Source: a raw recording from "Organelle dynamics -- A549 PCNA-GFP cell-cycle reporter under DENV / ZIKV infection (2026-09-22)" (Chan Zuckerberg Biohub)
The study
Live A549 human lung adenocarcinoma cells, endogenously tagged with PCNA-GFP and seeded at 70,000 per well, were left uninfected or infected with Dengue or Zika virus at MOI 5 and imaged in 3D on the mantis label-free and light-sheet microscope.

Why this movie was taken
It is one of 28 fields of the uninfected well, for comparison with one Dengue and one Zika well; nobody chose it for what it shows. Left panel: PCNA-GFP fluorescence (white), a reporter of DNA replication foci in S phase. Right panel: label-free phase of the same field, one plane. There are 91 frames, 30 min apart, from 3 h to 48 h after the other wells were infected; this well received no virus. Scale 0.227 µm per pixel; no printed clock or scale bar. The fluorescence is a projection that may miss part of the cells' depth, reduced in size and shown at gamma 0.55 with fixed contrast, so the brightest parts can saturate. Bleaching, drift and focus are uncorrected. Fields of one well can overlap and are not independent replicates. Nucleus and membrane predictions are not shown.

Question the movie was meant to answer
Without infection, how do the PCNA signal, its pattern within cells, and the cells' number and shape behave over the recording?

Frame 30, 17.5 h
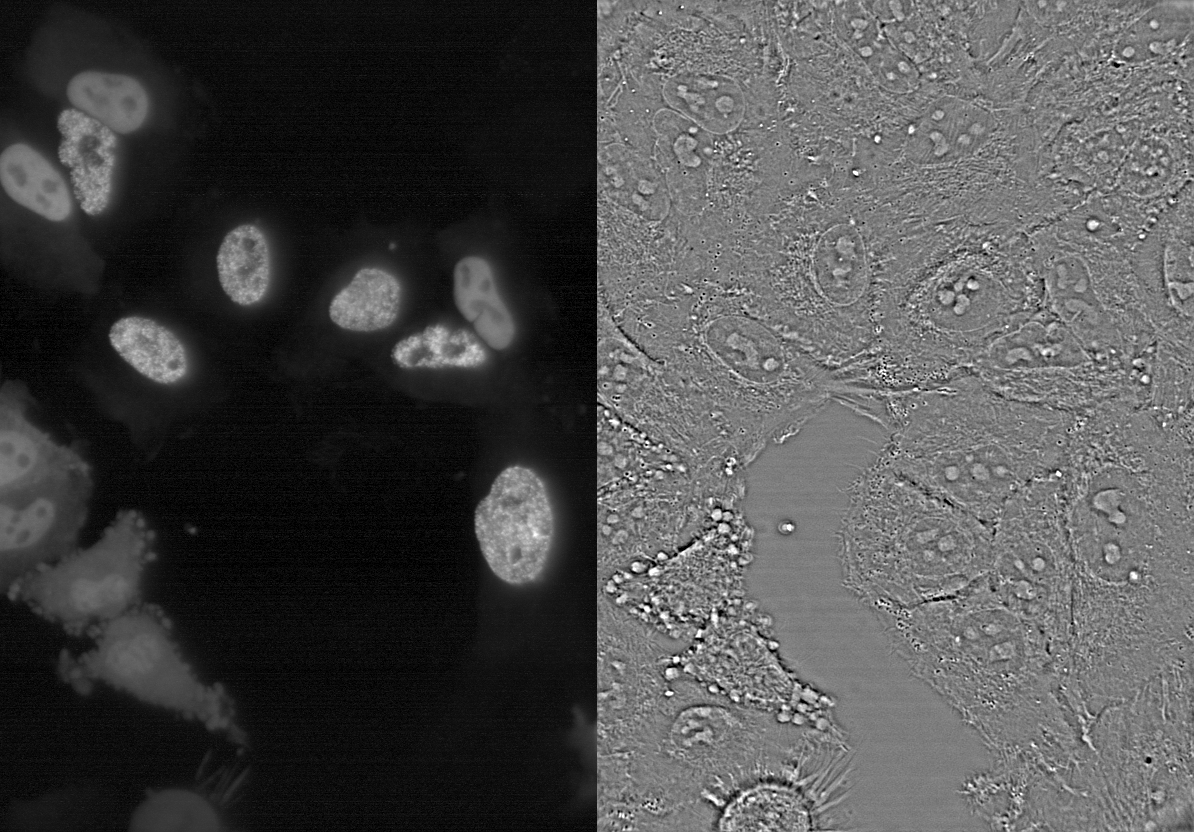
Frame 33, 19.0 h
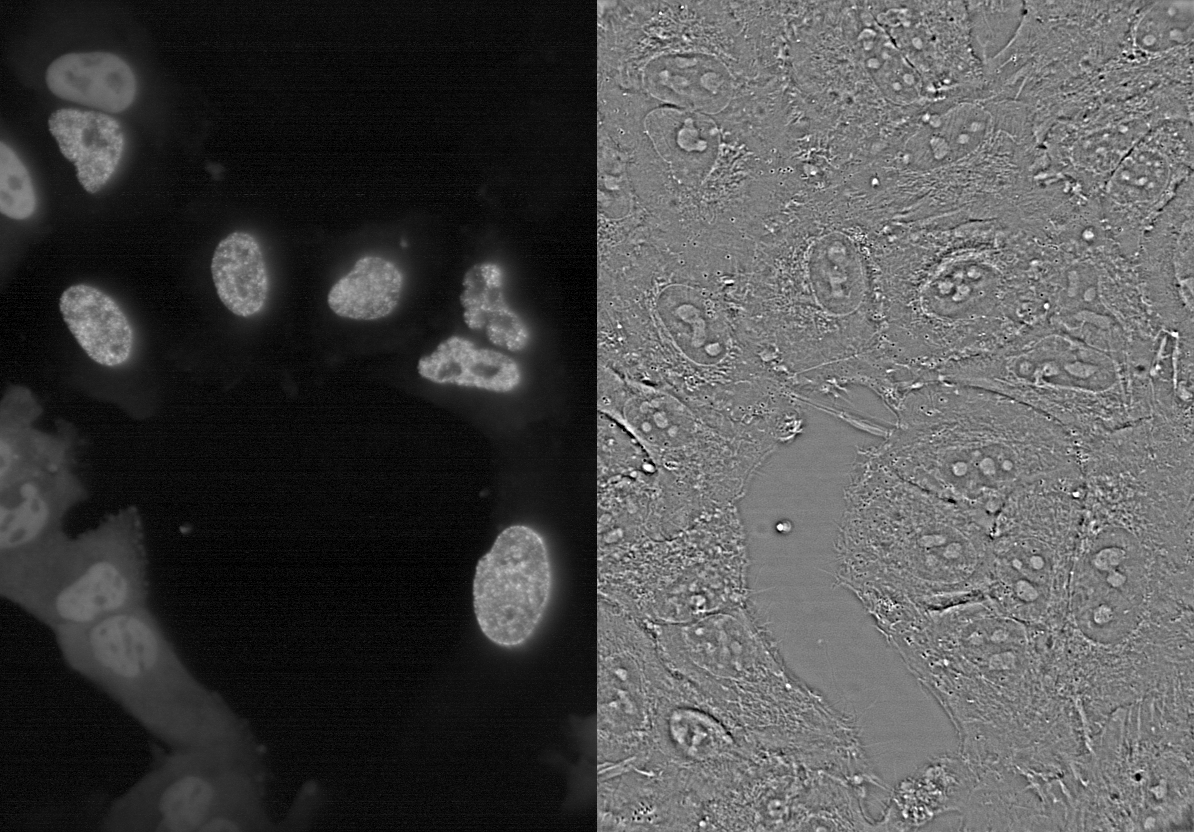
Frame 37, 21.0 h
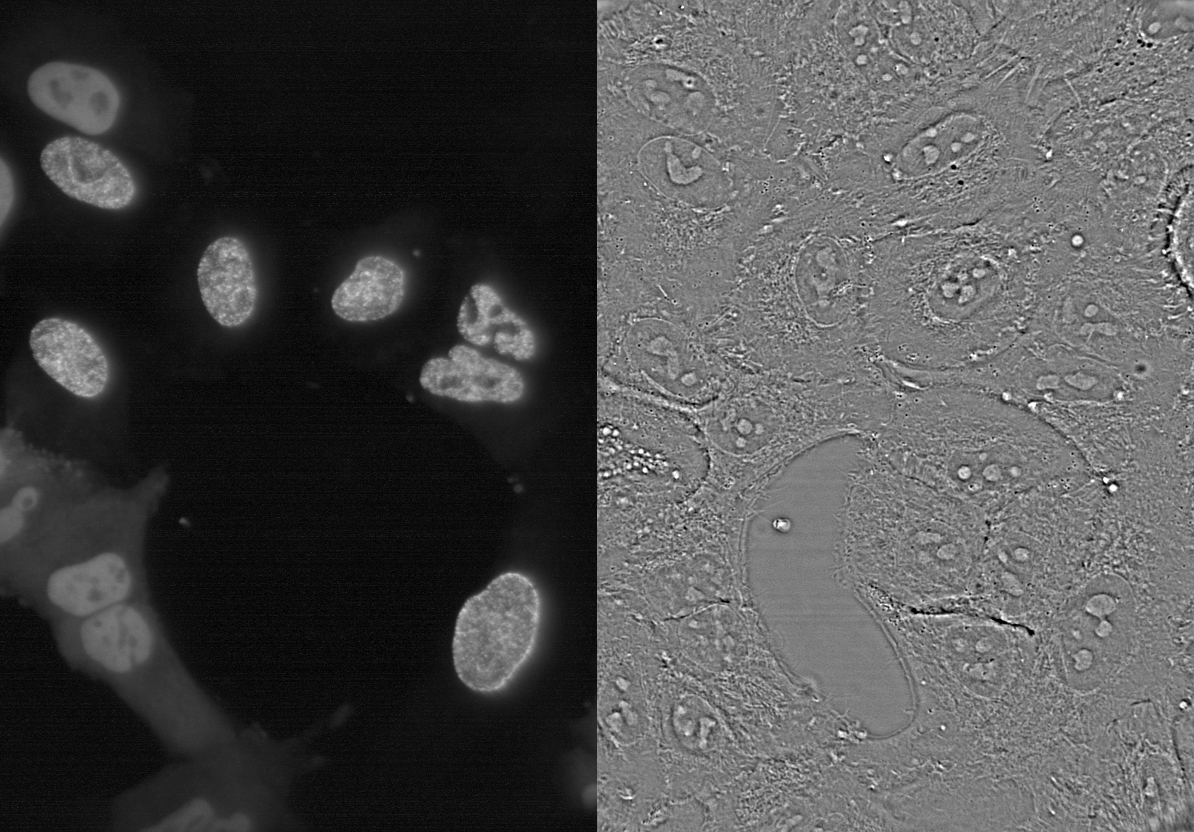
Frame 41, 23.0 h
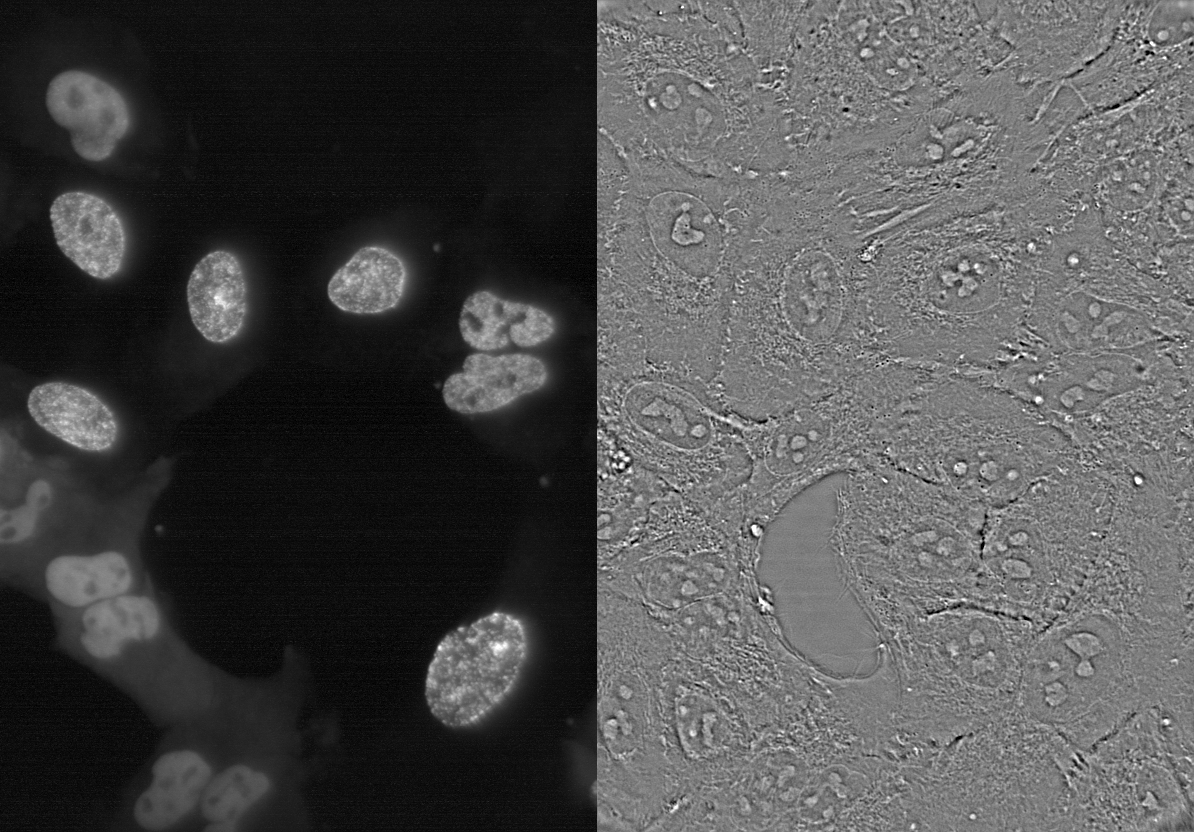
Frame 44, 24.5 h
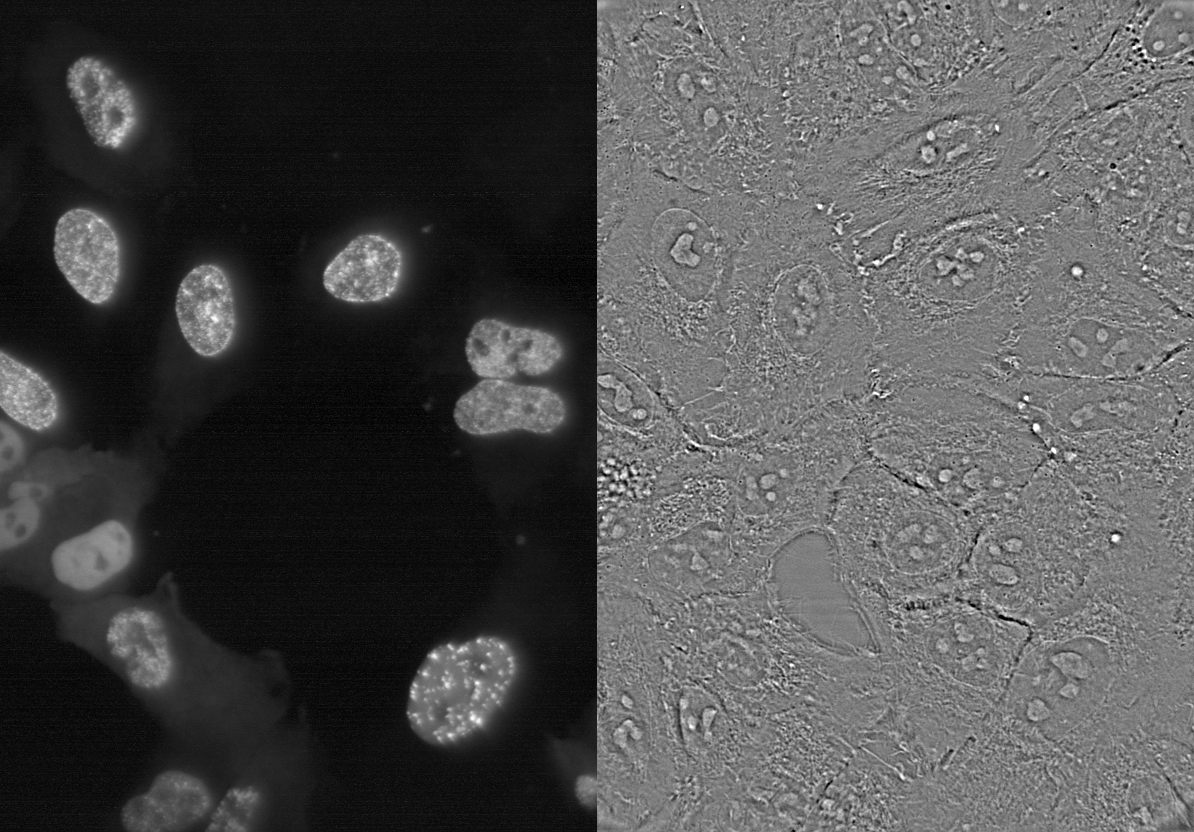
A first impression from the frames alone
Sisters that enter S 5.5 h apart converge to mitosis within half an hour. Seen: G1 lasts about 6 h in one daughter and 11.5 h in the other. S lasts about 17 and 13 h, and the cells round within about 0.5 h of each other near 43.5-44 h. The late starter's nucleus looks brighter in PCNA before and during S than its sister's. Inference: longer G1 may let replication factors (PCNA, licensed origins, dNTP capacity) build up so that S runs faster, or a timer or size control may set total cycle length independently of S entry. Chance is possible with one pair.

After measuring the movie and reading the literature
One late-starting sister cell catches up
Two sister lung cancer cells began copying their DNA 5.5 hours apart yet divided half an hour apart, but this was the only one of five sister pairs with a start gap of 2.5 hours or more to do so, and a larger published study of other human cells found no such compensation.

What could not be tested comes first: cell mass, 3D PCNA totals and replication rate are not in these movies, so no mechanism is shown.

The first reader's timing is right for its one pair. The heart-shaped cell rounds at frame 29 and both daughters can be followed to their own divisions. The lower spends 6.5 h in G1, 17 h in S and 3 h in G2; the upper 12, 13 and 2 h. They start S 5.5 h apart and round at 43.5 and 44 h, in fluorescence and in phase. The late starter is brighter in PCNA: about 1.2-fold soon after birth and 1.7-fold in mean, 1.45-fold in integrated projection, during S. Nuclear thickness may contribute, and late-S values are partly saturated.

Is this compensation? I completed seven sister pairs: three in this field and four in three other uninfected fields of the same well. Five pairs, two of them censored, had an S-entry gap of 2.5 h or more; only the heart pair divided within 0.5 h. One pair kept its gap after a slightly longer S, one overtook by 3 h, and the two censored ones stayed apart. A timer that fixes total cycle length is therefore not supported.

A weaker link is not excluded. The later starter's S was shorter in 3 of 5 completed pairs with a gap and its G2 in 5 of 5 (p = 0.03, uncorrected, and S and G2 share a scored endpoint). The pooled slope of -0.97 leans almost wholly on two pairs; sign-flip tests give p = 0.19 for S and 0.09 for S plus G2. A model of independent phases gives so steep a slope rarely (0.4% or less), which counts against my reading, but it was fitted to the same few cells. Losing slow pairs at the movie's end biases the slope by only -0.03.

The PCNA idea splits. Brightness did not follow G1 length; the later starter was dimmer in 3 of 5. But the brighter sister had the shorter S in 5 of 6 pairs (p = 0.06), a post hoc correlation carried by two pairs.

No paper accompanies the data. Chao 2019 ran the decisive comparison with the same kind of reporter in other human lines and found sister differences in one phase unrelated to those in another. Liu 2024 shows larger cells run shorter S and G2, a known route to partial compensation. I read the heart pair as most likely independent variation that happened to cancel, perhaps helped by size.

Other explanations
(a) Size- or growth-dependent S and G2 (about 20%): the longer-G1 sister enters S larger. For: Liu 2024 reports S and G2-M length falling with initial mass in RPE-1 and HeLa; G2 was shorter in the later starter in 5 of 5 completed pairs with a gap (sign-flip p = 0.03; 0.06 without P1; one of several tests, uncorrected). Against: mass not measured; the upper nucleus is smaller in projected area; S and G2 share a scored endpoint; G2 differences of 0.5-2 h are 1-4 frames; S was longer in 2 of 5. 
(b) More nuclear PCNA goes with a shorter S (about 15%): for: the brighter sister had the shorter S in 5 of 6 measured pairs (one-sided p = 0.06; pooled Spearman -0.53 to -0.56, p = 0.055-0.078). Against: post hoc; T2 goes the other way; the P2 difference is only about 3%; P1 and R1 carry it; thickness can mimic it; no held-out pairs were measured. Longer G1 building up PCNA is not supported: Spearman +0.23 to +0.24, p about 0.46, and the later starter was dimmer in 3 of 5 pairs with a gap (P3, Q1, T2). 
(c) Timer fixing total cycle length (under 5%): 4 of 5 pairs with a 2.5 h gap contradict it. 
(d) Identity swap, missed onset, spliced frames (under 2%): excluded by crops, abrupt onset and phase. 
(e) Loss of slow pairs at the movie's end: simulated bias of slope about -0.03 only.

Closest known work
Nearest: PMC6423720 (Chao 2019; opened). Same: PCNA-foci timing of G1, S and G2 in sister cells. Found: phases uncorrelated within RPE, U2OS and H9 cells, phases correlated between sisters, and 'no correlation between the differences in sibling cells' phase durations for any pair of phases' (text citing Appendix Fig S11A, not viewed). Differs: not A549, 10 min frames, large sample. Left as new here: one A549 pair, and an unproven within-pair link of PCNA brightness to S length. PMC10769027 (Liu 2024; opened): S and G2-M lengths fall with initial mass; no sister test found in the passages read. PMC5464964 (Zerjatke 2017; opened): endogenous PCNA tag; sisters often differ in G1 length; passages read do not relate PCNA level to S length. PMC5720591 (opened): states that MCM loading in G1 influences S length; not sisters, not PCNA. PMC5077699 (abstract only): mitosis insulated from earlier phase variability.

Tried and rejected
Automatic watershed tracking lost or merged nuclei in several frames (lower nucleus f33, f45, f47) and gave odd areas for other pairs, so boundaries were read by eye, by one unblinded reader, and PCNA was rechecked with fixed-disk percentiles. A check swapped the two P2 PCNA values; its PCNA correlation is discarded for a check. Not measured for PCNA: Q2 (upper daughter has a split nucleus) and Q3. Dengue field pair: one sister died, the other was not seen in S in frames viewed. Main P5: one sister left the field; the other ran about G1 7, S 17, G2 3 h. Field 0213 Q3: both sisters had S of about 14.5 h with a 1 h G1 gap (no compensation in S); one lay mostly off the edge, so its division was not scored. Field 0126: no complete pair. The simulation p-values for the slope (0.004 and 0.0007) go against my reading but rest on a gamma model fitted to the same cells and a post hoc choice, so I give more weight to the sign-flip tests, which have low power.

